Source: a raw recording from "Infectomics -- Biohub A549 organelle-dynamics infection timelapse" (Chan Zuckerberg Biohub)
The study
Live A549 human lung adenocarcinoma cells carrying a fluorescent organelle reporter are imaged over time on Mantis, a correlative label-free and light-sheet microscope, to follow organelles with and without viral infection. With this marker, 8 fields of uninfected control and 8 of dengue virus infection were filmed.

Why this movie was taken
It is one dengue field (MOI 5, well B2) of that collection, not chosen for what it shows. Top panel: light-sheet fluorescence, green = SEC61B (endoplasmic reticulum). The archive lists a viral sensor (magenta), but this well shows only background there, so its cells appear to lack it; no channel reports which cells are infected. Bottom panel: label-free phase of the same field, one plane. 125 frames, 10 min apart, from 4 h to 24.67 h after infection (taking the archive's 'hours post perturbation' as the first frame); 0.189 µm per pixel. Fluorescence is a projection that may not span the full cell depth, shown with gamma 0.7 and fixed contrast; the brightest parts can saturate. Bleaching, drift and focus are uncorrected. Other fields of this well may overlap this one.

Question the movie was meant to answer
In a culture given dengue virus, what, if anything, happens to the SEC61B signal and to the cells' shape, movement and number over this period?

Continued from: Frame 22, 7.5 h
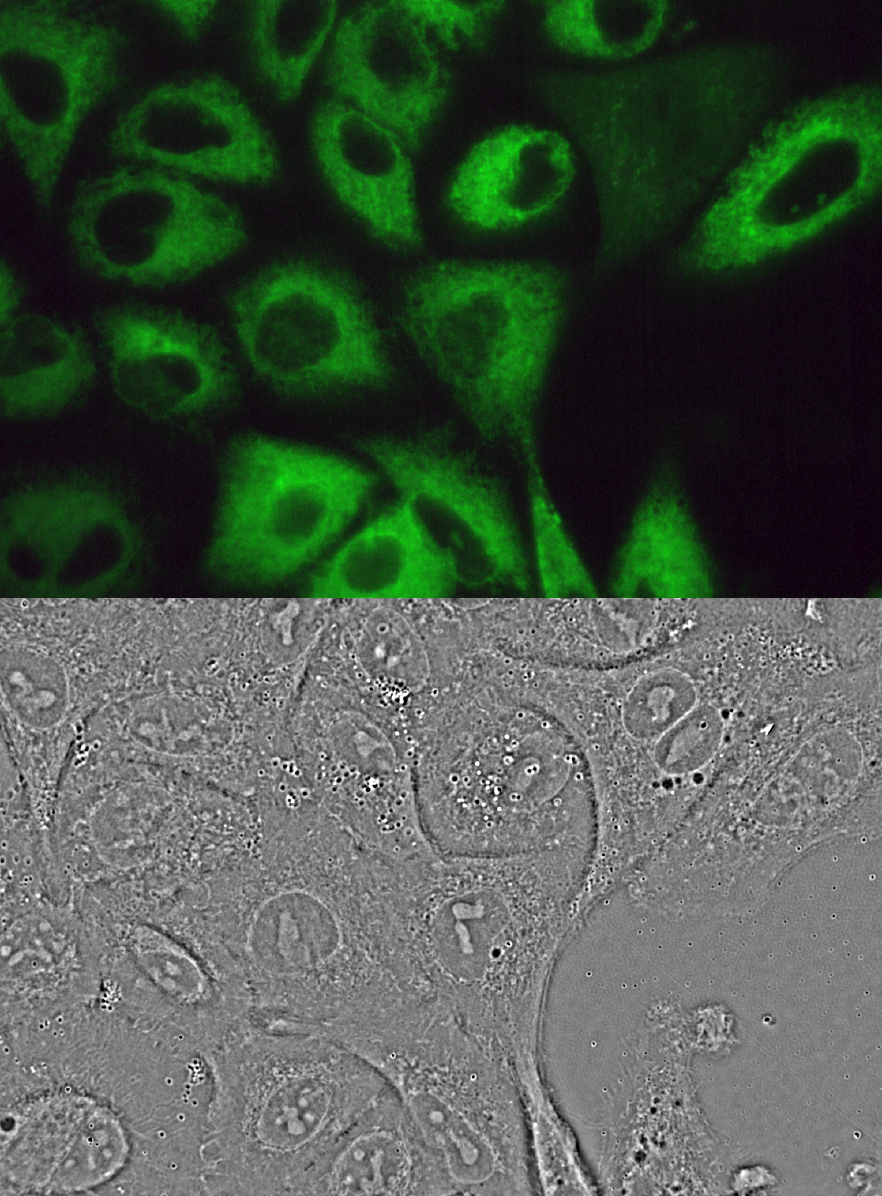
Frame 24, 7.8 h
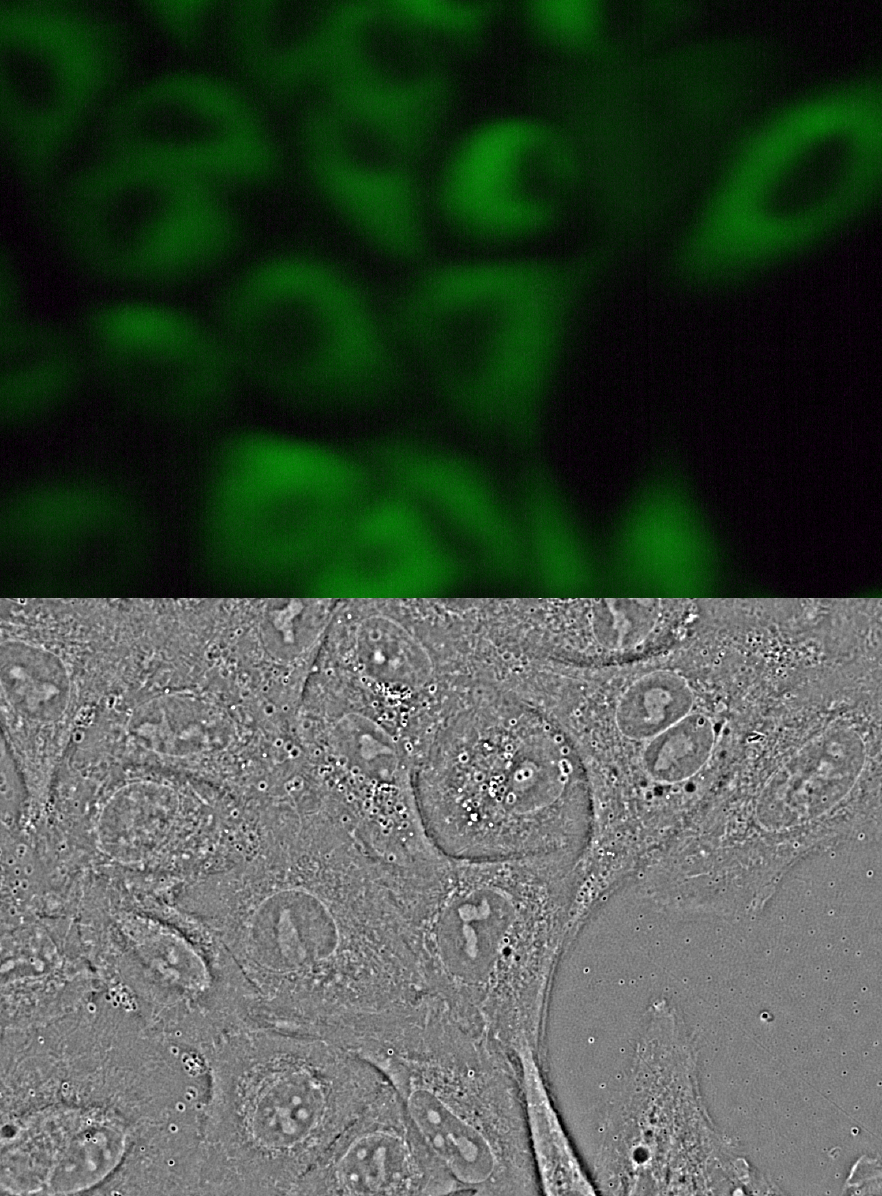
The migrating cell on the open substrate pauses and reshapes its front rather than advancing further. Its broad, ruffled lamella loses the knobbly folds at its side by 7.7 h and narrows to a point by 7.8 h, while its tip gains almost no ground. Actin-driven protrusion has probably collapsed along the flank and persists only around the anchored tip. The slender edge cell facing it tightens into a smooth, thick-bordered spike, consistent with tension on its remaining adhesion. At 7.7 h SEC61B in the central cell's arm still reaches toward this cell.

The cell with two nuclear gaps loses the sharp border around its nuclear region, and both nuclei keep nucleoli, so temporary thickening now fits better than the early rounding suggested before.

The abrupt dimming and blurring of SEC61B in every cell at 7.8 h is fluorescence defocus, not ER loss: phase still shows intact nuclei, nucleoli and spread cells. No division, death or viral damage is evident.

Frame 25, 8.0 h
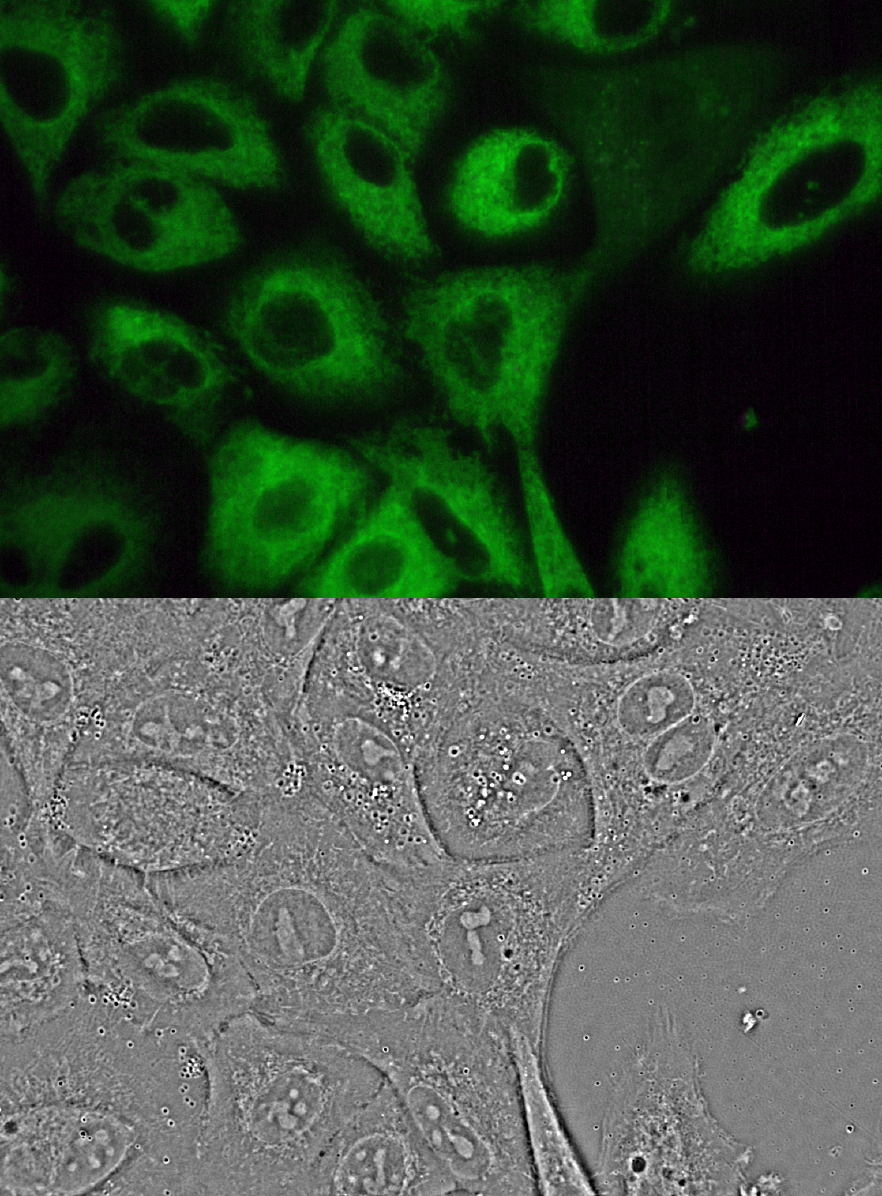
A cell on the sheet's far side is contracting and thickening, probably rounding toward mitosis. At 7.8 h phase still outlines its nucleus. By 8.0 h its body has a sharp border with short, probably retraction, fibres along one side, and coarse granular cytoplasm replaces the nuclear outline. SEC61B has a smooth margin there and spares two lobes separated by an ER band, in place of the single kidney-shaped gap at 7.7 h. These lobes could be a deeply indented nucleus in late prophase or chromosome space just after envelope breakdown; without a DNA or lamin marker the movie cannot tell them apart. The compact cell next to it relaxes: its nucleus widens and keeps nucleoli, with ER bands still crossing, supporting crowding or folding.

Refocusing restores the perinuclear ER in every cell, confirming that the earlier dimming was optical. The central cell's ER arm still meets the slender cell's tip, and the migrating cell remains stalled. A small SEC61B-positive fragment appears on bare substrate, probably shed cell material from an unseen source.

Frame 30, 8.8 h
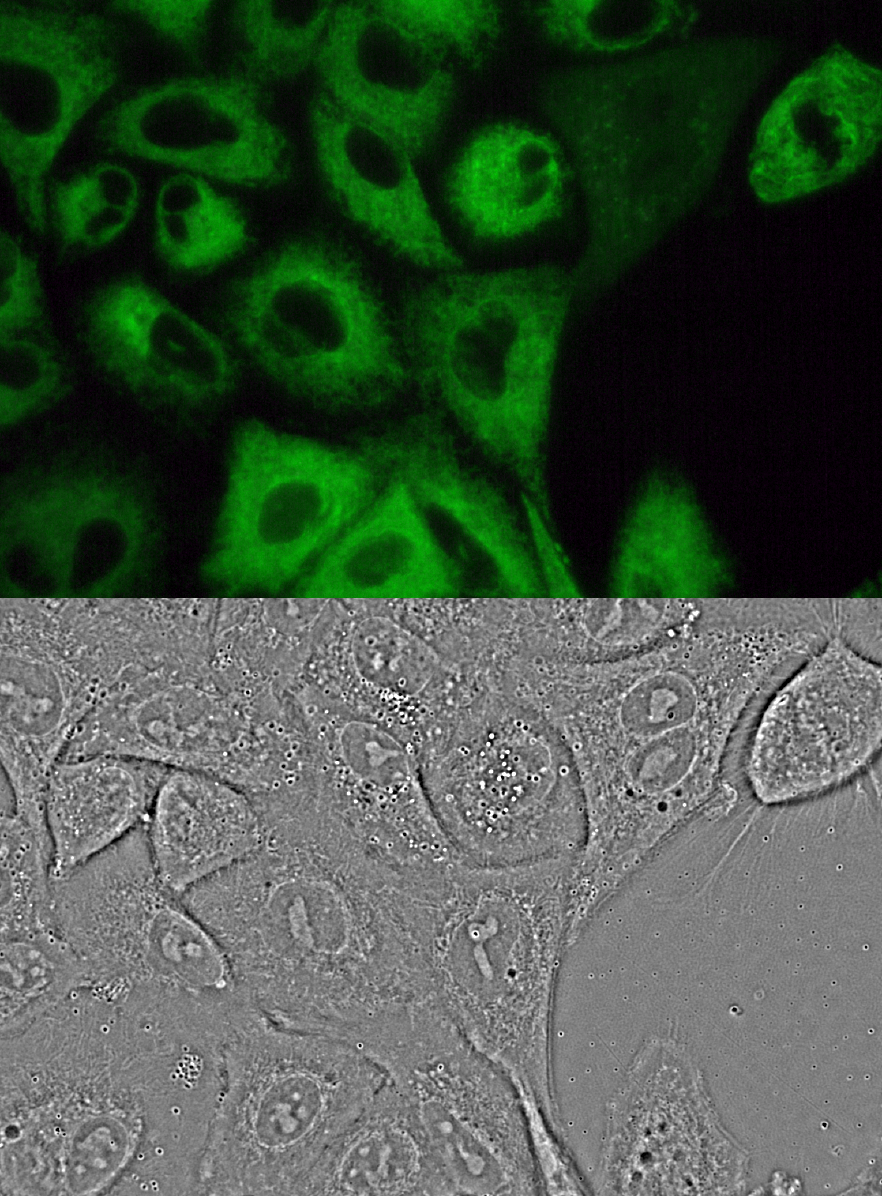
The contracting cell on the sheet's far side was in mitosis, and it has now divided. It is fully rounded on retraction fibres at 8.2 h, with a clear zone at its centre, furrowed at 8.3 h and split by 8.5 h. By 8.8 h both daughters are flattening but still touch at a narrow point, possibly the midbody bridge. In each, SEC61B encloses two small gaps at 8.5 h that enlarge by 8.7 h with an ER band between them, suggesting that envelopes are re-forming around lobed or separate nuclear masses.

The bright cell bordering open substrate is probably entering mitosis next. An ER fold indents its nucleus at 8.7 h, as prophase microtubules can do in other cells; by 8.8 h the cell has contracted sharply, leaving long retraction fibres, and phase loses its nuclear outline.

The central cell's link to the slender cell thins to strands by 8.8 h as that cell withdraws. Proliferation therefore continues, without visible viral damage.

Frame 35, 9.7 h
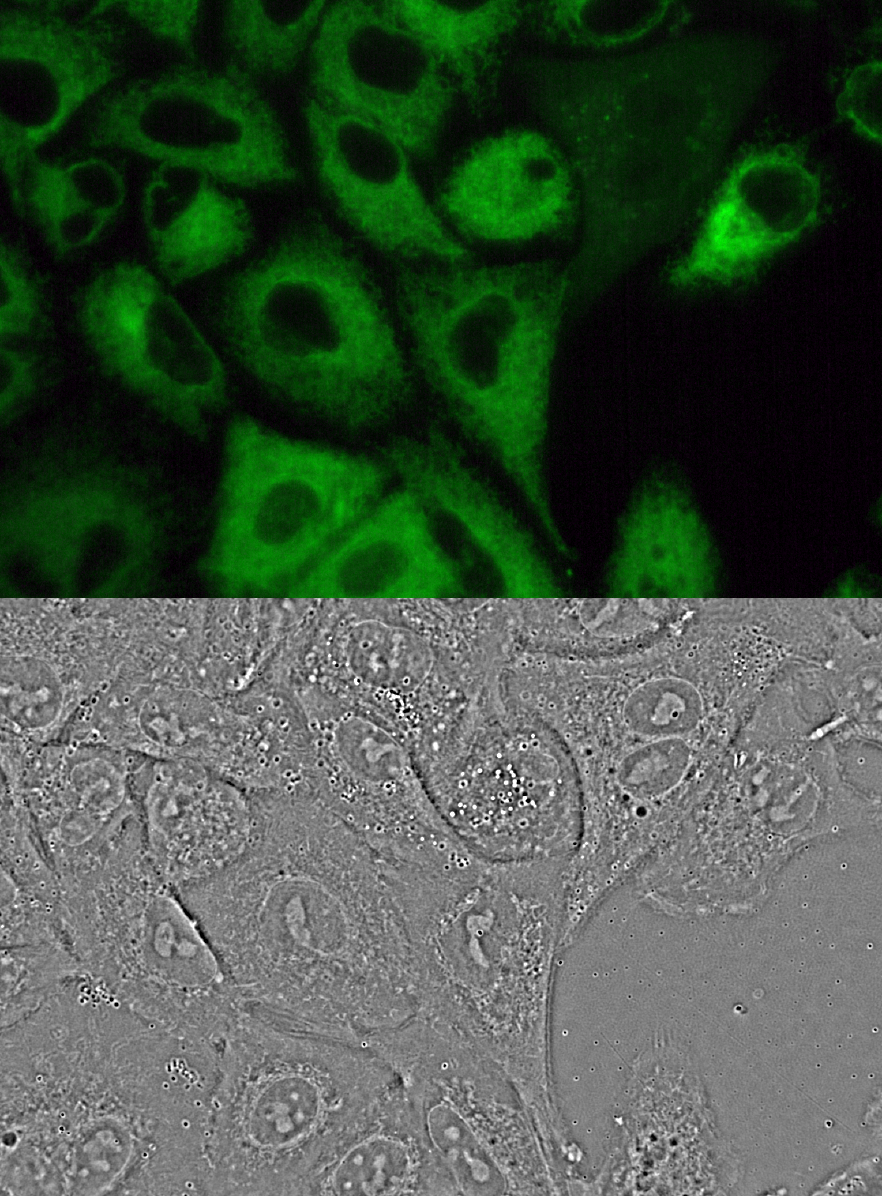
The cell bordering the open substrate has divided, confirming the suspected mitotic entry. It is still one compact, ER-banded body at 9.0 h at the field's edge; by 9.2 h it has split, with a sister mostly outside the field. The visible daughter spreads quickly, throwing a ruffled lamella onto the free substrate by 9.3 h, with ER lagging behind it. SEC61B outlines a growing round nuclear gap by 9.5 h, and phase shows nucleoli at 9.7 h, consistent with envelope re-formation and nuclear expansion. ER packs into a wedge away from the sister, probably on the old spindle-pole side; a refractile rod where the sisters meet is probably the midbody.

The earlier pair flattens further, and ER bands still cross their nuclear regions. The slender cell has withdrawn, leaving the central cell's ER arm drawn into a tail. A thick, granule-rich cell beside the dim binucleate cell loses one of its two nuclear gaps, perhaps through nuclear repositioning. Three completed divisions argue against a general block to proliferation so far.

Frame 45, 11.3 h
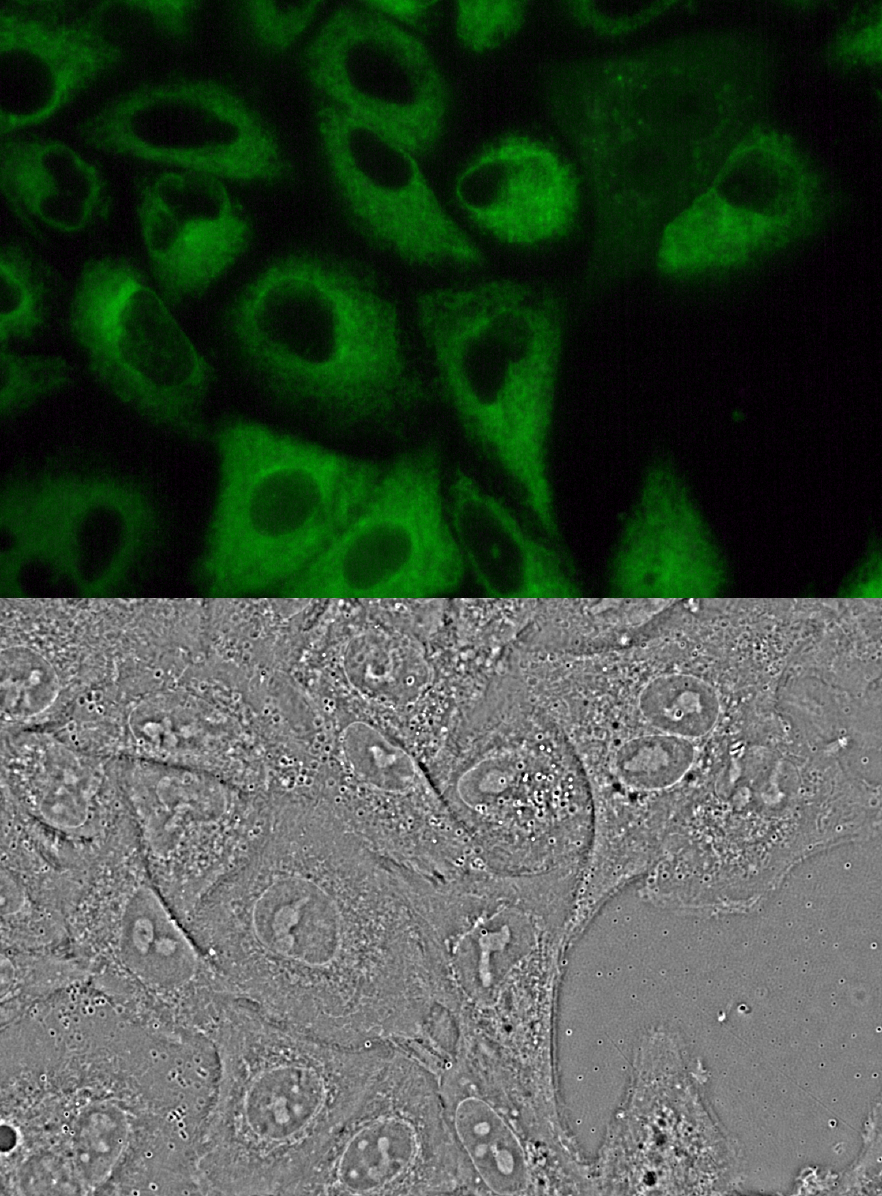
The new daughter at the open substrate is settling into interphase. Its concentrated ER wedge spreads and dims by 10.5 h, more consistent with flattening than reporter loss. The rod between the sisters persists at 11.0 h but is not evident at 11.3 h, so the midbody has probably been cut or released, roughly two hours after furrowing.

Where the sheet meets the field's top edge, another cell divides. It still has a nuclear gap at 10.3 h, is round with ER across its visible body at 10.5 h, and has parted into two SEC61B-filled cells by 11.0 h, about half an hour after rounding, as in the earlier divisions.

The granule-rich cell reverses its internal layout. Two SEC61B-poor gaps appear at 10.2 h; by 10.5 h one large nuclear gap lies on the opposite side, wrapped by a thin ER rim, and the granules shift the other way. This supports nuclear movement or rotation, probably driven by motors and the cytoskeleton. The earlier sisters keep ER-indented nuclei, so lobing outlasts division. The central cell briefly carries a cluster of dark vesicles beside its nucleus around 11.0 h. The migrating cell's front ruffles, then narrows without advancing. ER elsewhere remains continuous, with no clear viral damage.

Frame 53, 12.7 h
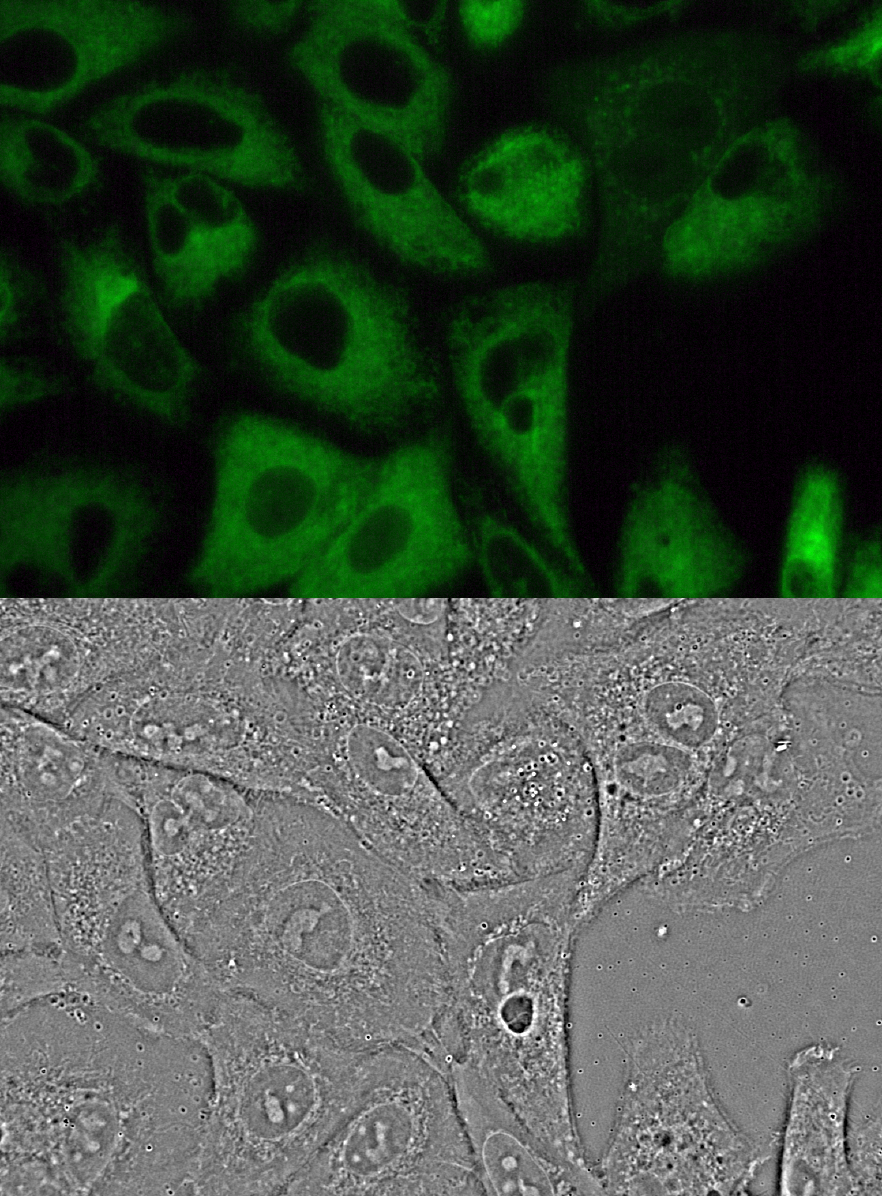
The central cell is forming a large vacuole beside its nucleus. Phase shows a tiny inclusion, about 2.4 µm across, at 11.8 h, growing to 3.7 µm by 12.2 h and 5.7 µm by 12.7 h; its dark interior, unlike the dense nucleoli, suggests dilute fluid. SEC61B is excluded from it but marks its rim, so the vacuole either displaces surrounding ER or is swollen ER itself. An enlarging macropinosome or endolysosome is probably the simpler explanation. Extensive ER-derived vacuoles form in Zika-infected cells (PMC6971992), but a single one does not establish infection here.

A slender, SEC61B-bright cell migrates onto the open substrate behind a ruffled front, with ER filling its body by 12.2 h and a nuclear gap visible at 12.7 h. Its neighbour's front retracts by 11.8 h, then ruffles and re-extends with little net gain.

One earlier daughter's nucleus resolves into separately outlined lobes divided by ER, so it may be multilobed or fragmented since mitosis. The granule-rich cell's nuclear gap shrinks again, consistent with continued nuclear repositioning. No cell is clearly dying.

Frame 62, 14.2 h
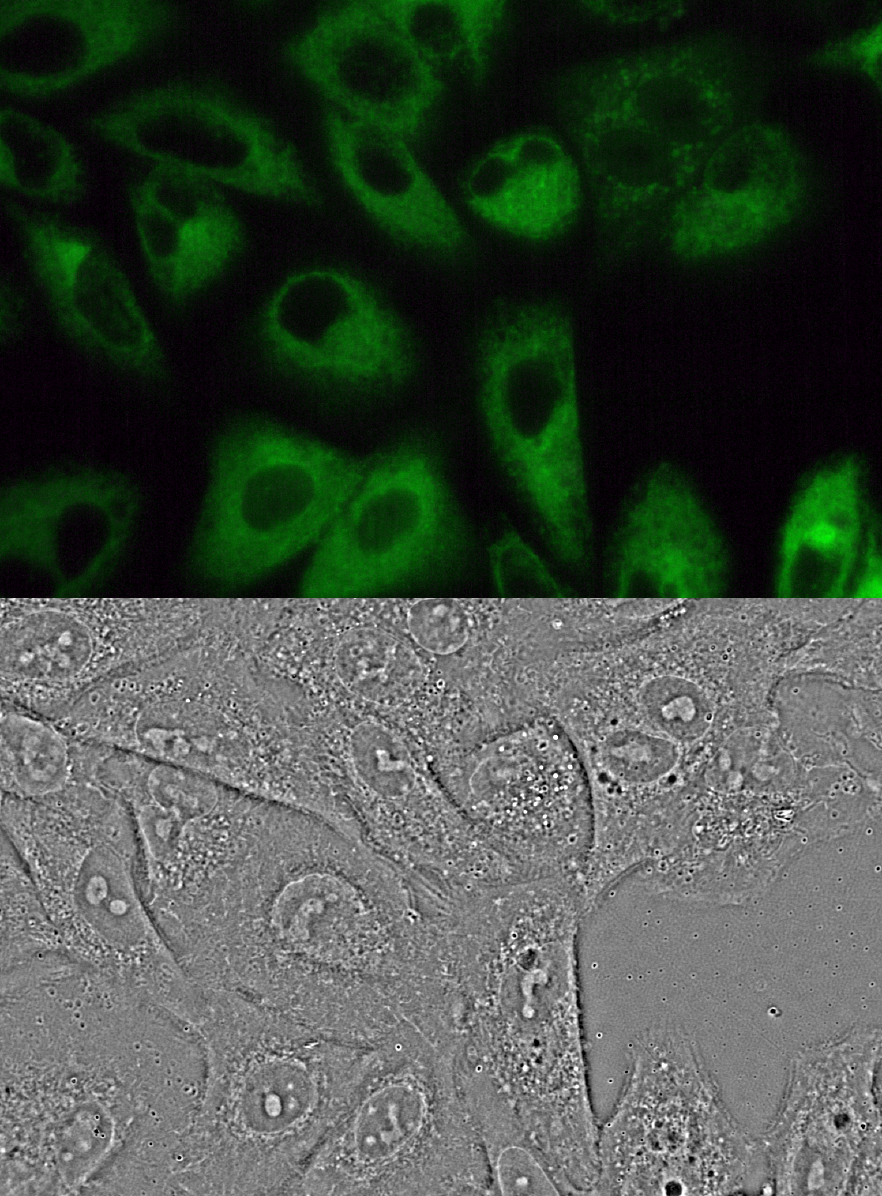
The central cell is dismantling its large vacuole, so the swelling was reversible. By 13.0 h the vacuole breaks into a cluster of smaller compartments separated by SEC61B-positive strands. An irregular vacuole is back at 13.2 to 13.3 h, shrinks to a small inclusion beside the nucleus by 13.7 h, and by 14.2 h only scattered small dark vesicles remain and ER fills its place. Repeated fission and fusion with fluid loss, as in macropinosomes or endolysosomes, fits better than lasting ER dilation, though no endosomal marker confirms it.

The dim binucleate cell is gathering SEC61B puncta in rings around both nuclei. Their count inside the cell rises about 1.5-fold from 12.8 to 14.2 h while the cell stays spread with intact nuclei, and overall sharpness changes little. ER delivered to lysosomes, clustered ER or reporter aggregates would all look like this; the cell's very low reporter level also makes autofluorescence possible.

The slender migrating cell broadens steadily over the open substrate, with SEC61B concentrated beside its nucleus, where the cell is probably thickest. One of the top-edge daughters flattens and shows a nucleus with nucleoli. The granule-rich cell regains two nuclear gaps, and the broad cell in mid-sheet packs its ER to one side of its nucleus. No cell is clearly dying.

